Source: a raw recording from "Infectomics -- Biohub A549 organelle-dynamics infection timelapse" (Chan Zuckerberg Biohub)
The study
Live A549 human lung adenocarcinoma cells with fluorescent reporters are filmed on Mantis, a combined label-free and light-sheet microscope. With this marker the archive has 45 dengue virus fields (MOI 5, five wells) and 9 uninfected control fields (one well).

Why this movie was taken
It is one field of that collection, made to follow organelles during infection; nobody chose it for what it shows, and it may be uneventful. Well A4, dengue virus, MOI 5. Left: fluorescence, green = SEC61B (endoplasmic reticulum), magenta = pAL40 (viral infection reporter). From general knowledge, not the record, such sensors are anchored in the endoplasmic reticulum and move into the nucleus once the viral protease cuts them. Right: label-free phase of the same field, one plane. 67 frames, 30 min apart, 3 to 36 h after infection (taking the archive's 'hours post perturbation' as the first frame); 0.227 µm per pixel. Fluorescence is a projection that may miss part of the cells' depth, shown at gamma 0.7 with fixed contrast; the brightest parts can saturate. No correction for bleaching, drift or focus. Fields of one well can overlap.

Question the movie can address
Do the reporter, the endoplasmic reticulum marker and the cells' appearance change over these hours, and if so when and in which cells?

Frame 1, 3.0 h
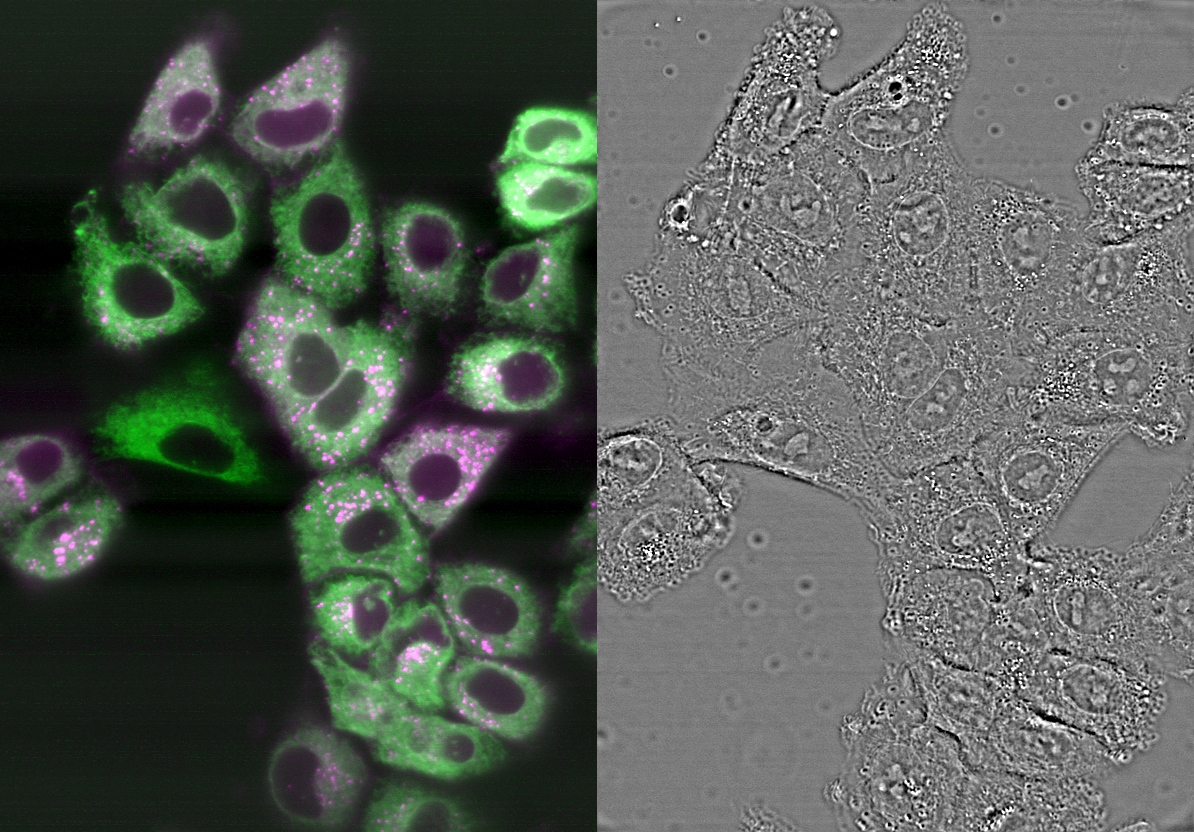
These A549 cells are lung epithelial cells that form a flat, cohesive island, and dengue virus is about to compete for their endoplasmic reticulum. SEC61B belongs to the channel that threads new proteins into the ER, so it marks the organelle where, in other work, dengue translates its polyprotein, cuts it with the NS2B-NS3 protease and folds the membrane into replication sites. The pAL40 reporter is probably tethered to the same membrane until that protease frees it to enter the nucleus, as in a published sensor of this design [PMC9640912], so the film asks when, and in which cells, this happens.

At 3 h the cells look early in infection or not yet productively infected. In most, the ER spreads as a fine mesh from the nuclear envelope toward the periphery, with SEC61B levels differing widely between cells. In the lower cluster, several nuclei are already kidney-shaped around a dense SEC61B zone rich in reporter puncta, so this arrangement can exist before any cleavage shows; it is probably the ordinary crowding of organelles around the centrosome. The reporter largely overlaps the ER and also collects in cytoplasmic puncta, perhaps lysosomes or aggregates. Most nuclei exclude it; a faint nuclear haze, clearest in the two cells at the island's upper tip, could be basal leakage or out-of-focus light, so it is not yet evidence of cleavage. One spindly cell at the island's edge shows almost no reporter and may be unable to report infection. In phase, the cells are well spread, with intact nuclei and distinct nucleoli.

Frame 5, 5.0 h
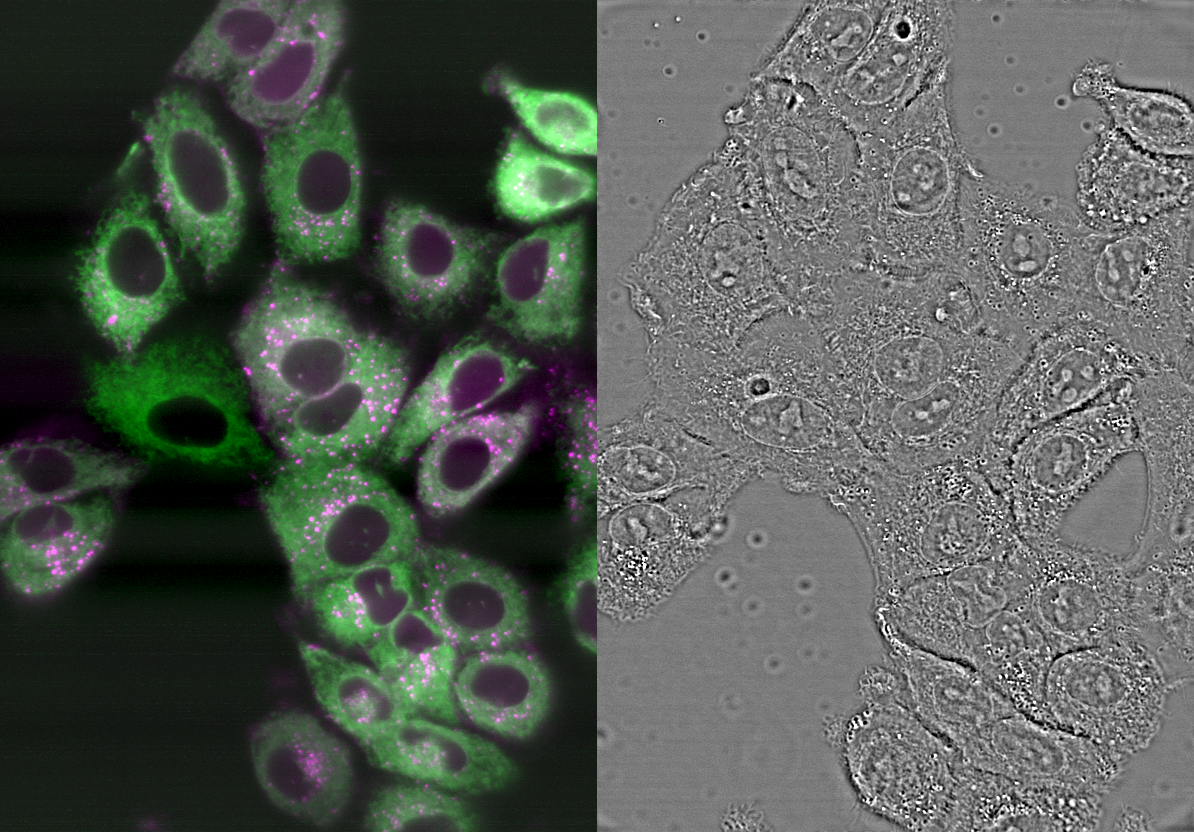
The cells are mainly crawling and respreading, while their ER shows no sign of viral takeover. The two cells at the upper tip close the gap between them, and the cell with almost no reporter widens from a spindle into a broad sheet, its ER fanning out with it; its narrow form was therefore a passing state of spreading. Beside the gap in the island, a rounded cell elongates against its neighbour, whose reporter puncta look fewer and dimmer by 5 h, perhaps through turnover or movement out of view.

No nucleus gains reporter steadily. The haze in the tip cells was already there and persists without clear brightening, which favours basal signal over new cleavage. SEC61B keeps its perinuclear-to-peripheral mesh, and nuclei and nucleoli look intact. In other dengue infections these hours cover entry and the first rounds of translation, so protease is probably still too scarce to detect, though some cells may simply be uninfected.

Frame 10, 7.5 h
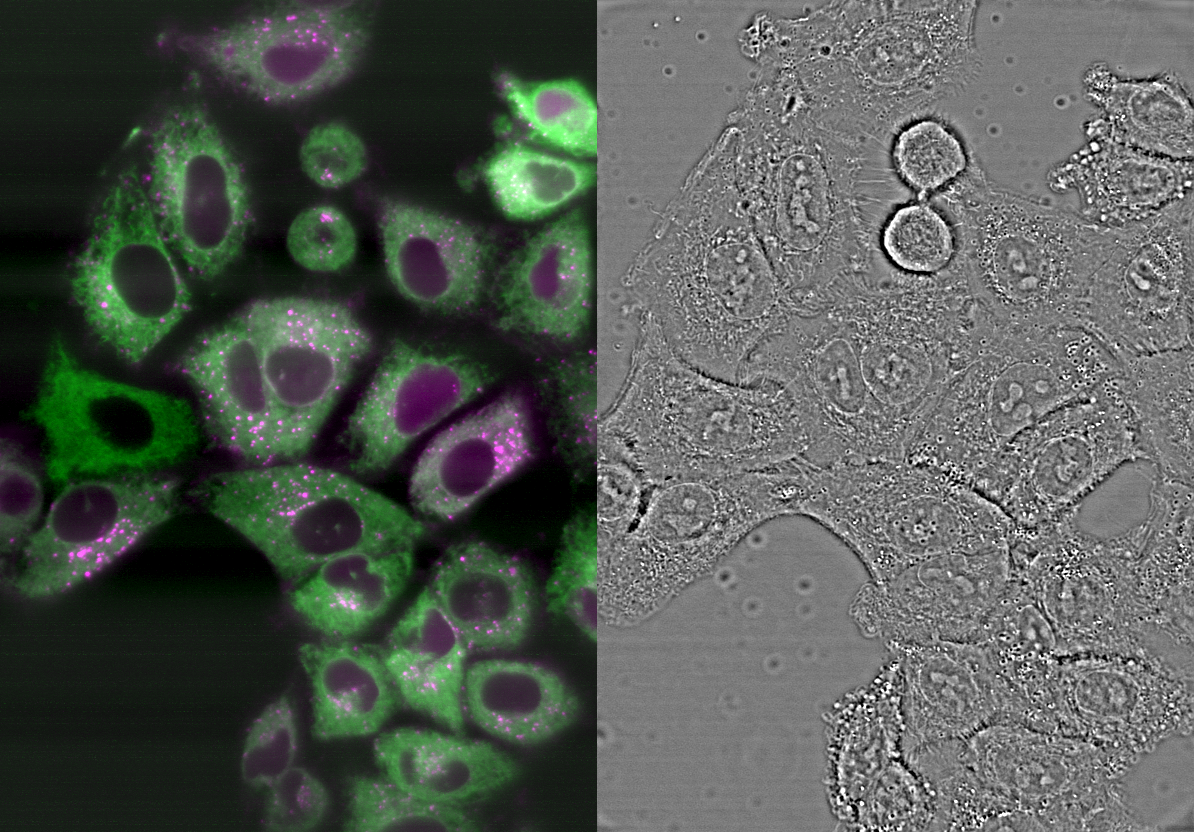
The cells are still cycling, and the first plausible sign of viral protease appears in one that has not divided. At the island's lower edge, a cell rounds up with its chromosomes aligned at 5.5 h, becomes two daughters by 6 h, and these respread. Near the top, another rounds by 7 h, its SEC61B-marked ER kept out of the chromosome region, and by 7.5 h it has split into two spheres joined by a narrow bridge. Division this normal argues against severe viral damage in these two cells, but does not show they are uninfected.

A cell near the island's upper right edge gives the clearest nuclear gain: reporter in its nucleus rises by about 60% from 5.0 to 7.5 h. Protease probably is starting to free reporter from the ER, close to the onset of about 8 h seen with a similar sensor in other cells [PMC9640912], though the nucleus also folds around puncta, which could add signal; persistence would strengthen the case. In the pair beside the gap, the upper cell's nucleus already holds more reporter than its neighbour's but stays nearly level until 7.0 h and is only slightly higher at 7.5 h, so cleavage there is no more than possible. Most other nuclei stay dim, and the tip cell's haze does not rise.

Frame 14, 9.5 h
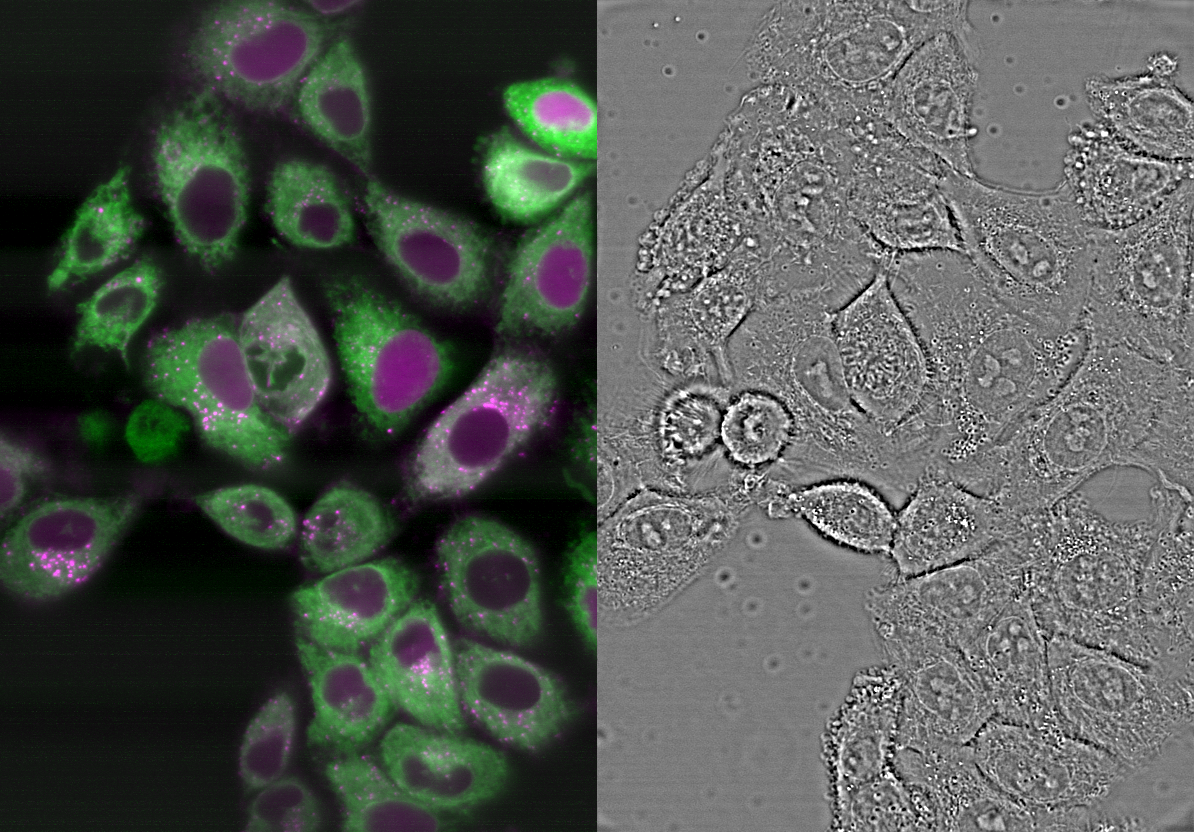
Viral protease probably is now freeing reporter in several cells while their neighbours keep dividing. In the upper cell of the pair beside the gap, nuclear reporter doubles between 7.0 and 9.5 h as the cytoplasm becomes mostly SEC61B; the nucleus stays much the same size from 8.5 h, so flattening is a weak explanation. The cell near the upper right edge, which began to brighten earlier, keeps rising, and by 9.5 h the left cell of the touching couple in the island's centre joins them. The upper tip cell's nucleus also brightens modestly, so its haze may no longer be just basal.

The couple's right cell instead enters mitosis at 9.5 h: its ER and reporter surround a branched chromosome mass, and its cytoplasm stays reporter-rich, suggesting little cleavage. Three other cells divide by 9.5 h, including the one with almost no reporter, whose daughters inherit that lack. The earlier pair of daughters respreads with re-formed nuclei. Infection, if present in these cells, has not yet blocked division, and interphase ER keeps its ordinary mesh.

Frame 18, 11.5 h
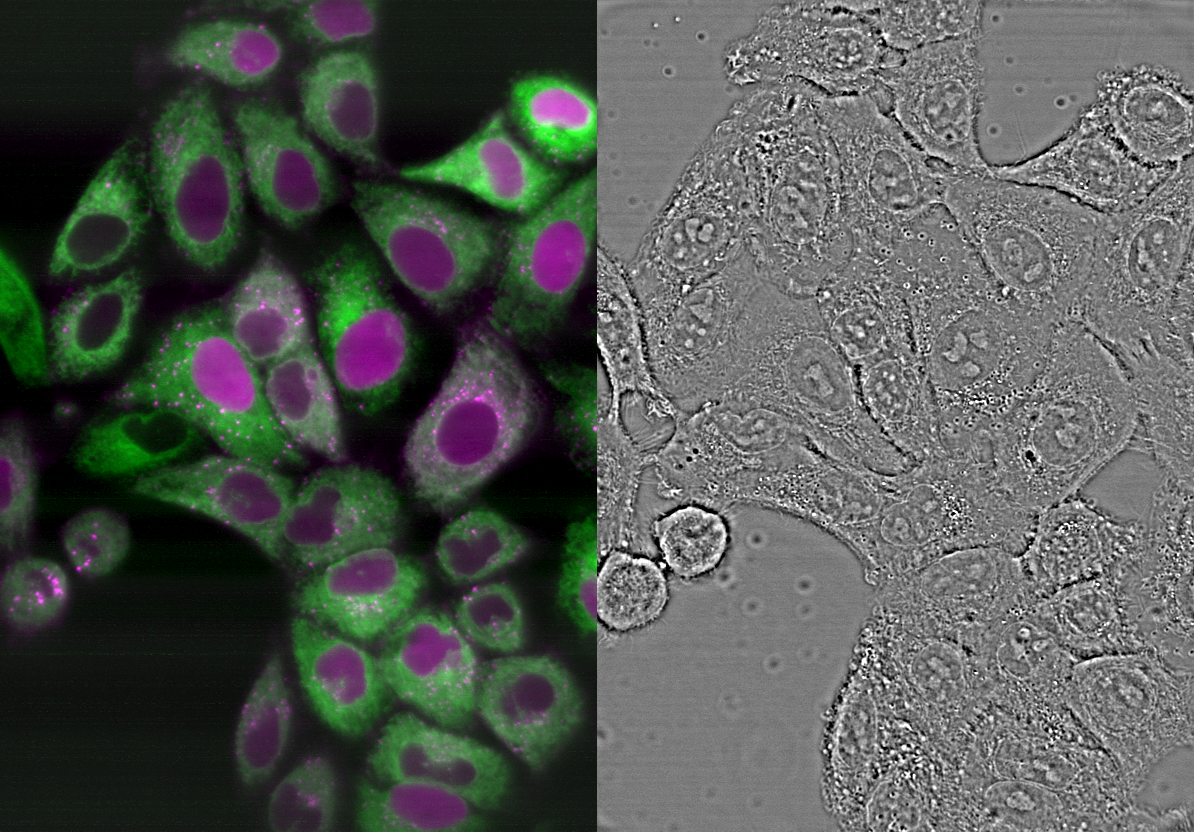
Viral protease probably keeps freeing reporter in more cells, and this does not stop division. In the central couple, the left cell's nucleus roughly doubles its reporter from 9.5 to 11.5 h while its cytoplasm becomes mostly SEC61B with scattered puncta. Its partner divides by 10.0 h, and the daughters keep reporter-rich cytoplasm and much dimmer nuclei, so touching neighbours clearly differ, as uneven or staggered infection would predict. By 11.0 h the lower daughter has a small SEC61B-rimmed body beside its nucleus, probably a micronucleus formed around a chromosome left out at that division. At the upper right edge, the lower cell spreads and its nucleus fills too; several nuclei in the lower cluster brighten more modestly.

The upper tip cell is informative: it enters mitosis at 10.5 h, has divided by 11.0 h, and by 11.5 h both daughter nuclei hold reporter again. Soluble reporter re-imported after the envelope re-forms would explain this, suggesting that a cell with some cleavage can still divide.

Two more cells divide, in the lower cluster and at the lower left edge. The ER mesh shows no clear remodelling.

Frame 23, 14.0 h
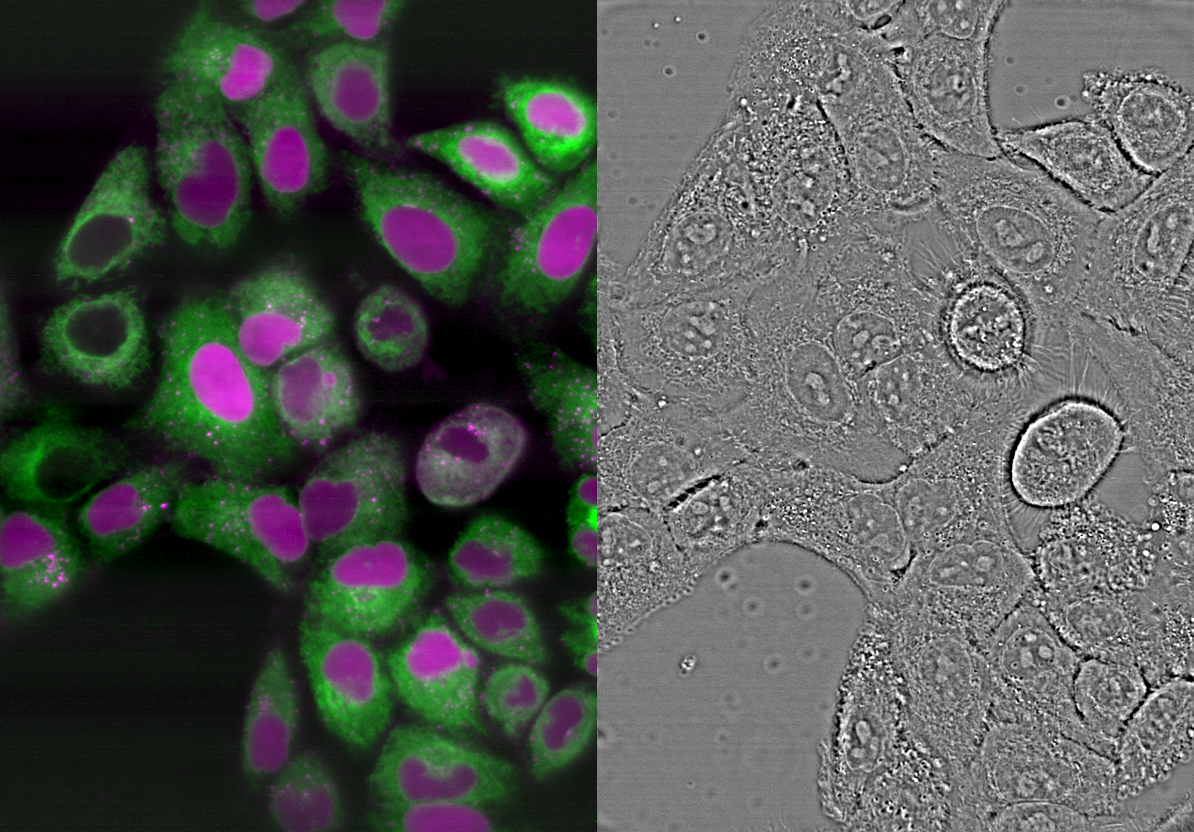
Viral protease probably keeps freeing reporter in more cells, and even a strongly positive cell still enters mitosis. In the pair beside the gap, both nuclei are bright with reporter at 13.5 h, the lower one having brightened only gradually. By 14.0 h both cells have rounded up, trailing retraction fibres, and their ER surrounds irregular zones that are probably chromosomes. The bright nuclear pools disappear in that step, as expected if envelope breakdown lets soluble reporter disperse; nuclear refilling in the daughters would confirm it. Death is less likely with this ordered ER exclusion.

In the central couple, the earlier neighbour contrast is narrowing: the divided cell's upper daughter fills its nucleus steadily, while its sister lags. Sisters inherit similar contents, so replication or protease may be diverging between them. Nuclei along the bridge and in the upper island also brighten, whereas two cells at the left margin keep dark nuclei, which argues against a field-wide imaging change.

Another lower-cluster cell divides by 13.0 h. The interphase ER remains a mesh.

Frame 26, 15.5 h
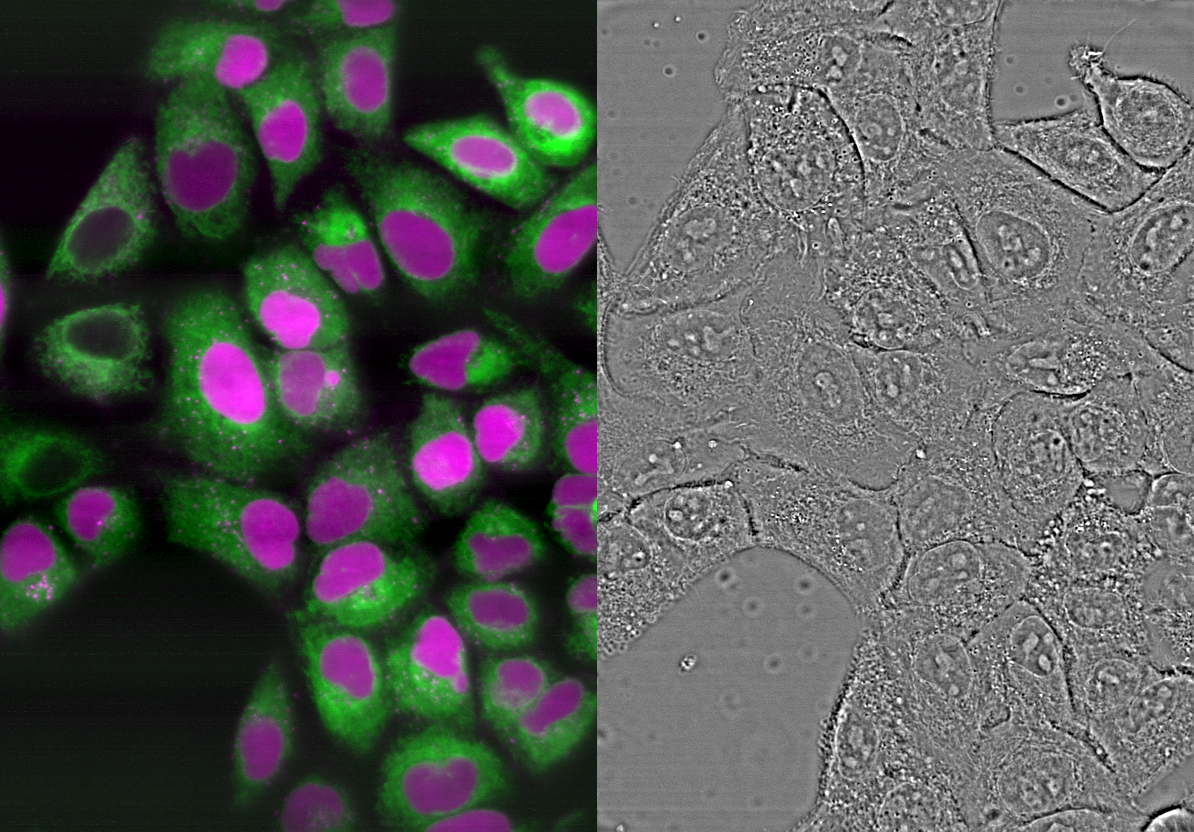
Both cells of the pair beside the gap complete mitosis, which confirms that their rounding was division and not death. By 14.5 h each has produced two daughters, and all four re-formed nuclei already hold reporter, as expected if previously cleaved, soluble reporter is re-imported once the envelope closes. The lower cell's daughters keep brightening to 15.5 h while their cytoplasm shifts toward SEC61B, so continuing import, probably with further cleavage, adds to the inherited pool.

The upper cell's daughters differ: SEC61B gathers in a compact patch on one side of each nucleus, facing away from the sister. Incomplete respreading could explain this, but so could viral membrane reorganisation; persistence would favour the latter. The upper daughter's nucleus becomes lobed, perhaps through folding or imperfect segregation.

In the central couple, the lagging sister remains dimmer than her twin, while the small body beside her nucleus, rimmed by SEC61B like a nuclear envelope and present since division, fills with reporter; this fits a micronucleus that imports the cleaved fragment. Of the two left-margin cells, the upper one's nucleus gains only faint haze, too little to call cleavage, and the lower one's gains none.

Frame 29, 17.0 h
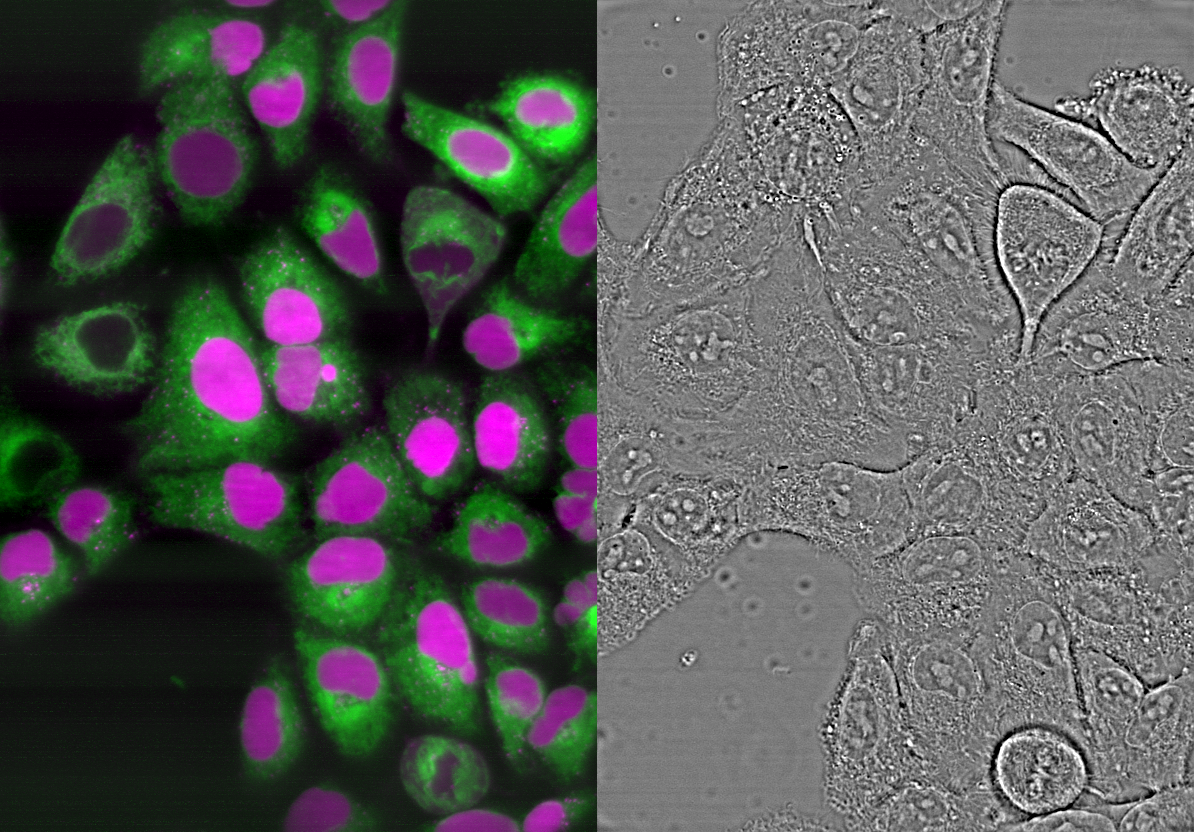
Viral protease probably has been active for hours in many of these cells, yet reporter-positive cells still enter mitosis. By 17.0 h two have rounded up, one to the right of the lobed-nucleus daughter and one at the bottom of the lower cluster. Each held a full nuclear pool at 16.5 h; now reporter is diffuse and SEC61B surrounds a chromosome zone, as envelope breakdown would produce.

Dense SEC61B beside nuclei stands out more sharply as reporter leaves the cytoplasm. Several cells in the lower cluster and one in the upper island show a dense ER zone that flattens or indents the nucleus. Some lower-cluster nuclei already had such notches at 3 h, and uninfected A549 cells in this collection form them too, so viral membrane reorganisation is possible but not needed to explain them; the brightest-nucleus cell of the central couple lacks such a zone. The two left-margin cells keep an open mesh, even though reporter has started to rise in the upper one's nucleus. Among the gap pair's daughters, the upper one keeps its compact patch while its nucleus smooths, favouring folding over missegregation; the patch in its sister loosens as it respreads.

The lagging sister's small body remains brighter than its nucleus.

